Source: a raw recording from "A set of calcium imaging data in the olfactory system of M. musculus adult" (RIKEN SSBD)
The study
In vivo two-photon GCaMP imaging of the adult mouse olfactory system (sensory neurons, their axon terminals, mitral/tufted cells), comparing activity during nasal airflow and during odors at several dilutions.

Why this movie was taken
It is one trial of a concentration series with amyl acetate, ethyl hexanoate and blank trials. The living mouse is tracheotomized, with artificial sniffing, one cycle per 0.6 s (inferred). The cells are olfactory bulb mitral/tufted cells expressing GCaMP3 (brighter when calcium rises), probably dendrites in glomeruli (inferred). Odor: amyl acetate 1:8100 (read from the file label). Stimulus times are not recorded; onset near 55 s is inferred from other sampled trials, and offset is unknown. Both panels show the same 473 x 24 µm strip, 0.66 µm per displayed pixel. Top: fluorescence, fixed contrast, lightly smoothed. Bottom: dF/F against the mean of 48-53 s, blurred 4 µm: black no change, red +30%, yellow +80%, white +150% or more, blue -25%, cyan -50%. There are 202 frames, 0.109 s apart, each the mean of 3 scans, covering 48.0-69.8 s of a 73 s recording. Motion and bleaching are not corrected, so drift can mimic signal changes.

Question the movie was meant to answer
Does mitral/tufted fluorescence change around the inferred odor time or with the sniff cycle, and if so where, when and in which direction?

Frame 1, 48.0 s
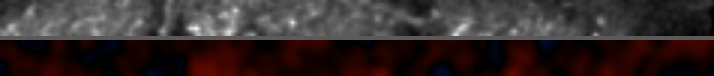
Mitral and tufted cells are the olfactory bulb's output neurons. Each typically sends an apical dendrite into one glomerulus, where axons of sensory neurons sharing one receptor type release glutamate onto it. Depolarization and spiking open calcium channels, and GCaMP3 brightens as calcium rises, with a lag of tenths of a second, so 0.6 s sniff cycles may appear only as ripples on slower changes. Periglomerular and other interneurons inhibit these cells, so odor can lower as well as raise their calcium. Sensory neurons can also respond to airflow itself, so artificial sniffing through the tracheotomized mouse's nose may drive the bulb before any odor arrives. The trial asks what dilute amyl acetate adds to that.

Here the strip, long enough to cross several glomeruli, shows mottled GCaMP3-labelled neuropil with brighter puncta and short streaks, probably dendrites cut at different angles. Dim gaps between them are perhaps vessels or borders between glomeruli. About 7 s before the inferred odor onset, calcium looks near its resting level: dF/F is patchy and mostly slightly positive, with a few small dips. The weak, broad elevation could be sniff-driven or spontaneous activity, but noise, bleaching or tissue movement could also produce it, and one frame cannot separate them.

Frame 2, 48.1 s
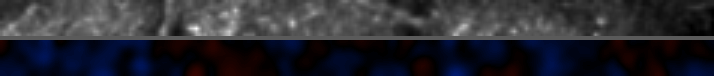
The mitral and tufted dendrites slip back from their weak, broad elevation, perhaps because the drive from the last sniff is fading. Within 0.11 s the elevation gives way to a patchwork of mostly small dips, about 4% below baseline in the first stretch of neuropil and closer to baseline elsewhere. Calcium must be pumped out of the dendrites and unbind from GCaMP3 before fluorescence falls, which usually takes a few tenths of a second, but a step of about 6% could be just the first part of such a decline. A small shift in focus as the brain pulses with heartbeat or breathing, or plain noise, could also produce it. One step cannot separate these, and a sniff ripple needs several 0.6 s cycles to test.

The dendrites beside the dim gap stay faintly above baseline in both frames, but two frames cannot show that they are more active. Swings of this size set the flicker that any later odor response must exceed.

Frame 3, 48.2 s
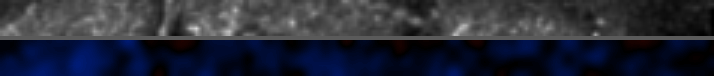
Fluorescence across the mitral and tufted dendrites falls further, now to slightly below baseline along most of the strip, with the deepest dip in the neuropil near one end. The dendrites beside the dim gap also lose most of their faint elevation, so they were not persistently more active.

Two downward steps in about 0.2 s, shared by several probable glomeruli, make independent pixel noise a poorer explanation than I suggested earlier. Calcium clearing from the dendrites after a sniff-driven rise would take about this long. So could a slow focus shift as the mouse breathes through its tracheal opening; heartbeat is probably too fast to dim successive averaged frames steadily. The puncta stay nearly in place, which argues against a large sideways shift but not a change in depth.

If sniffing drives the swing, the dendrites should brighten again near 48.6 s and repeat every 0.6 s. Synaptic inhibition is possible, but nothing here singles it out.

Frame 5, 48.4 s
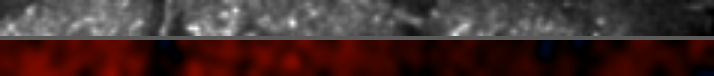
Calcium probably rises again in the mitral and tufted dendrites, about when the next artificial sniff would be expected to drive them. Fluorescence recovers from the dip to about 10% above baseline in about 0.2 s in the first stretch, in the dendrites just past the first gap and in the middle neuropil, but only to about 3% beyond the second gap. That is the right timescale for GCaMP3 following a brief burst of input.

The rise is not uniform: the middle neuropil and the dendrites beyond the second dim gap brighten first, then the neuropil on the far side of the first gap catches up and becomes among the brightest, while the early riser beyond the second gap hardly rises further. Such offsets would fit glomeruli with different sniff latencies, as described in other work, but one cycle this close to the noise cannot establish them.

The first dim gap stays near baseline, as an unlabelled vessel would. Against a purely neural reading, the thin process in the second gap changes shape and puncta sharpen, so returning focus may contribute. One fall and rise fits a 0.6 s rhythm but does not prove it. Odor is not expected yet.

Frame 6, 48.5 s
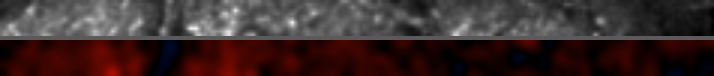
The mitral and tufted dendrites have probably passed the top of this small calcium swing. Fluorescence slips back toward baseline in the neuropil beyond the second gap, where a few patches now fall just below it, in the middle neuropil, and at the far end of the first stretch. The dendrites flanking the first gap stay about 10% up, their brightest spots near 14%, so the decline is uneven. Glomeruli with different sniff latencies or different amounts of airflow drive could produce this, but the differences are still about the size of the frame-to-frame flicker.

The swing peaked near 48.4 s, earlier than the 48.6 s I predicted. That date assumed the first frame caught a peak, whereas the dendrites may already have been declining then, so a 0.6 s cycle is still possible. The gap itself, with its thin process, stays near or just below baseline while its neighbours are bright, as sparsely labelled tissue would, so this is not evidence of inhibition. The next test is whether the neuropil reaches another trough near 48.8 s.

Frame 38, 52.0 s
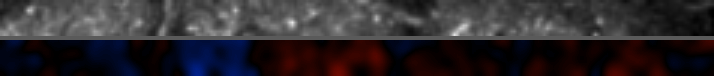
The mitral and tufted dendrites still swing with the sniff-length rhythm before odor is expected, and one group now has lower fluorescence. Troughs have recurred about every 0.6 s since 48.2 s, and most of the strip sinks to another near 51.8 s and recovers by 52.0 s, exactly six sniff cycles later. The middle neuropil and the dendrites beyond the second gap again recover first, while the first stretch lags, as though glomeruli had different sniff latencies. The lateral movement of the tissue is too small to make these swings, although breathing-linked focus shifts could still contribute.

The dendrites just past the first gap have been low since about 51.2 s, and stay roughly 4-11% below baseline through the last cycle, although they were clearly above it at 48.5 s. This patch is about 45 µm wide, roughly the size of a small glomerulus, and its edges are sharp. Weaker spontaneous drive or local inhibition could lower its calcium, and a local depth shift could mimic that. The same patch drifts down as far in a blank trial, so the dip needs no odor. Uniform bleaching would not pick out one patch.

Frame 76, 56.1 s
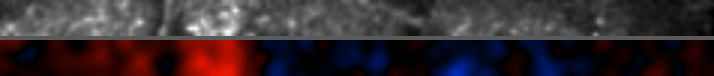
The dendrites just past the first gap have probably begun responding to amyl acetate. From about 52.2 s they recovered from their dip and pulsed with single sniffs, the largest reaching about 18% at 54.6 s and falling back. Then they climbed from about 8% below baseline at 55.5 s to about 24% above at 55.8 s and stayed up through 56.1 s, with only a small dip. The rise fills the same sharp-edged patch that was low earlier, so these dendrites probably share one glomerulus and its receptor input. Sensory glutamate release within one sniff could drive so fast a rise, and the timing fits the inferred onset. Spontaneous or airflow activity could also raise this patch, but earlier pulses did not last beyond a sniff.

The middle neuropil and the dendrites beyond the second gap change just before this. From about 55.2 s they fail to recover with the sniff and sink to about 10% below baseline at 55.9 s, rising again by 56.1 s, while the first stretch keeps rippling. Interneurons could be inhibiting them, or their airflow drive may have paused as the stimulus was switched. The deepest losses follow individual puncta and the bright streak. That is expected if calcium falls in labelled dendrites lying in dimmer haze, but a depth shift could look the same.

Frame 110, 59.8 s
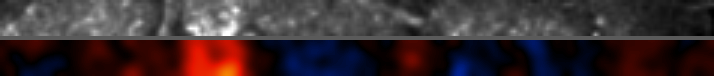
Amyl acetate now probably drives more than one glomerulus, each with its own time course. The first stretch, which had only rippled, fires four large sniff-timed pulses from 56.2 s, peaking about 23, 30, 28 and 17% above baseline, then returns to its small ripple by about 58.5 s. So brief a response suggests sensory adaptation or growing inhibition. The dendrites just past the first gap respond more strongly and for longer: their pulses reach about 50-60% near 56.5, 57.0 and 57.5 s, then decline to 20-30% by 59.2-59.8 s. They never return to baseline between sniffs, probably because each sniff adds calcium before the last has cleared. Two spots stay brighter than the rest, perhaps dendrites with stronger input.

The neuropil around the second gap, with its thin process, rises about 8% from 56.2 s and holds, so it may belong to a third, weakly driven group. The middle neuropil recovers only briefly near 56.4-57.0 s, then sits a few percent below baseline, down to about 8%, with its sniff ripple about halved. Lateral inhibition from the active glomeruli would explain that loss of rhythm, and uniform bleaching would not. The tissue barely moves sideways, but a depth shift is not excluded.

A shared trough near 59.6 s falls 13 sniff cycles after the one at 51.8 s, further supporting a 0.6 s rhythm.

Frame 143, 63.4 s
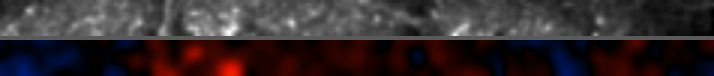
The dendrites just past the first gap lose most of their response, probably because amyl acetate has ended or their sensory input has adapted; without a recorded offset, the movie cannot separate these. After a last large pulse of about 43% at 60.0 s, most of the patch declines over several sniffs to about 7-17% above baseline, and at 62.9 s its centre reaches baseline. Two spots remain near 25-40% through the cycle. They may be dendrites with stronger input or slower calcium clearance, but they coincide with bright puncta and the neighbouring gap is also slightly raised, so a tissue shift could contribute.

The middle neuropil changes abruptly instead. It stays a few percent below baseline with a weak ripple until 61.3 s, then within 0.2 s jumps to about 8% above and resumes its full sniff swing. The patch is then still about 16-20% up and hardly changes, so release does not simply track the fading of its response. Inhibition or reduced drive tied to the odor's delivery may have ended at this sniff, with a brief rebound, though this is a guess. A sudden depth change is possible but would have to be local.

The shared trough near 63.2 s comes six sniff cycles after the one at 59.6 s. The patch peaks near 63.1 s, while its neighbours are falling, so its sniff drive lags theirs by about 0.1 s, as it already did before odor.

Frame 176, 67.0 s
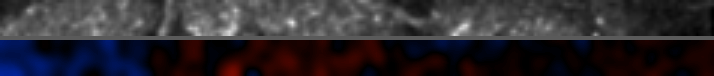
The dendrites just past the first gap keep a small part of their elevation about 11 s after it began, now as sniff-timed pulses on a sinking plateau. Pulse peaks shrink from about 20% above baseline near 64.2 s to 16% at 65.4 s and 14% at 66.5 s, then most of the patch falls near baseline by 66.9 s, with a punctate spot still raised. Residual odor or persistent firing could sustain this.

The shared trough near 66.8 s again comes six sniff cycles after the last. The patch brightens as its neighbours fall and is still low at 67.0 s as the middle neuropil recovers, so its later phase has repeated. A lag of about 0.1 s was present before odor, so it is probably a property of this glomerulus and its airflow drive rather than a trace of the odor, and it fits poorly with a depth shift dimming everything together.

The first stretch sinks slowly while still rippling, from about 3% below baseline on average at the start to about 8%, with troughs near 12%, deepest at its outer end. Lateral inhibition is a weak explanation because the patch's response has shrunk; bleaching, lower baseline activity or local tissue drift is likelier.

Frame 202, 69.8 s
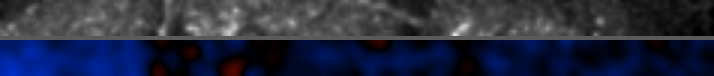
The mitral and tufted dendrites have mostly lost the odor-linked response but keep their sniff-length rhythm. The patch just past the first gap dips to about 7% below baseline near 67.4 s, then pulses again to about 8-10% above near 68.3 and 69.5 s, and is back near baseline by 69.8 s, with two small punctate spots still raised. A dip this small also occurred before odor, so it need not be an after-effect of the response. The shared trough at 69.8 s comes five sniff cycles after the one at 66.8 s.

Within this last cycle, the dendrites beyond the second gap brighten first, then the middle neuropil, then the patch and first stretch. This order has held since before odor. Staggered glomerular latencies would explain it, though tissue tilting with each sniff could look similar.

The first stretch nearly reaches baseline at 69.5 s, then sinks to about 12% below. Its rhythmic input probably persists, so tissue drift, bleaching or lower baseline activity fits better than lost airflow drive. The sustained rise in the patch, with the brief pulses in the first stretch, remains the best candidate amyl acetate response.

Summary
Sensory axons excite mitral and tufted cells in glomeruli, while local interneurons inhibit them; GCaMP3 reports the resulting calcium. From 48 s, before odor was expected, the dendrites rippled around baseline every 0.6 s, the sniff interval. Airflow-driven input probably contributes; sideways tissue motion is too small to explain the ripple, but focus shifts could add to it.

The dendrites just past the first gap dipped to about 10% below baseline near 51-52 s and had a brief rise of about 18% near 54.6 s. At about 55.6 s they began a sustained rise, stepped up again near 56.3 s and peaked near 57 s, about 58% above baseline on average and 75% at one spot. Ripples rode on this plateau, probably because each sniff added calcium before the last had cleared. The response faded gradually. Much of the patch was near baseline by 63 s, while the spot stayed raised until about 66.5 s.

Other stretches changed too. The first stretch gave four sniff-timed pulses of about 17-30% from 56.2 to 58.3 s, then stopped, and later drifted to about 7-8% below baseline on average. The neuropil around the second gap rose about 8% and faded from about 61 s. The middle neuropil fell about 10% from 55.2 s, recovered briefly, then stayed a few percent low with a weakened ripple until it rebounded at 61.5 s.

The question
Yes for increases. The largest is in one patch about 45 µm wide, probably one glomerulus, from about 55.6 s. The first stretch follows with a briefer increase from 56.2 s, and the second-gap neuropil with a small one. All three recur with amyl acetate at 1:2700. The blank trial shows a weaker rise in the patch, about 15% against 40% here over 56.4-58.8 s, and only about 4% in the first stretch. So most of the increase is probably due to amyl acetate, with a smaller part from airflow, spontaneous activity or leftover odor. The onset is still inferred.

Decreases are real in timing but less certain in cause. The middle neuropil also falls by about 3-4% in the blank over the same seconds, so not all of it can be odor-evoked inhibition. The late fall in the first stretch also appears, more weakly, in the blank.

The 0.6 s ripple runs through the whole movie and the blank, so it follows the sniff and does not need odor.

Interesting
1. Responding glomeruli differ in duration: the first stretch stops after about four sniffs while the patch continues for about 7 s or more. Both time courses are similar at 1:2700. Faster sensory adaptation or stronger feedback inhibition could shorten the first. Confidence is high for the difference, low for its cause. Imaging sensory terminals and dendrites together would separate them.

2. The middle neuropil is released abruptly at 61.5 s, while the patch is still active. This could mark the end of the odor or an airflow change. Confidence is moderate for the event, low for its cause, because a local depth shift could contribute. A recorded valve signal and a motion-reporting red label would test it.

3. Stretches peak at different points in the sniff: the dendrites beyond the second gap lead the middle neuropil slightly, the first stretch lags it by about 0.04 s and the patch by about 0.1 s. The order holds before and during this odor and in the blank, and does not follow position along the strip, so scan order is a poor explanation. During ethyl hexanoate at 1:300 the patch's lag shrank to about 0.02 s while the first stretch's grew to 0.08 s. Receptor-specific latency to airflow, shifted by some odors, would explain this; in other work mitral and tufted cells had diverse inhalation-linked latencies [PMC6597857]. Confidence is moderate for the order, low for the cause, because tissue tilt could contribute. Sniff-locked averages with recorded airflow and airflow-off controls would test it.

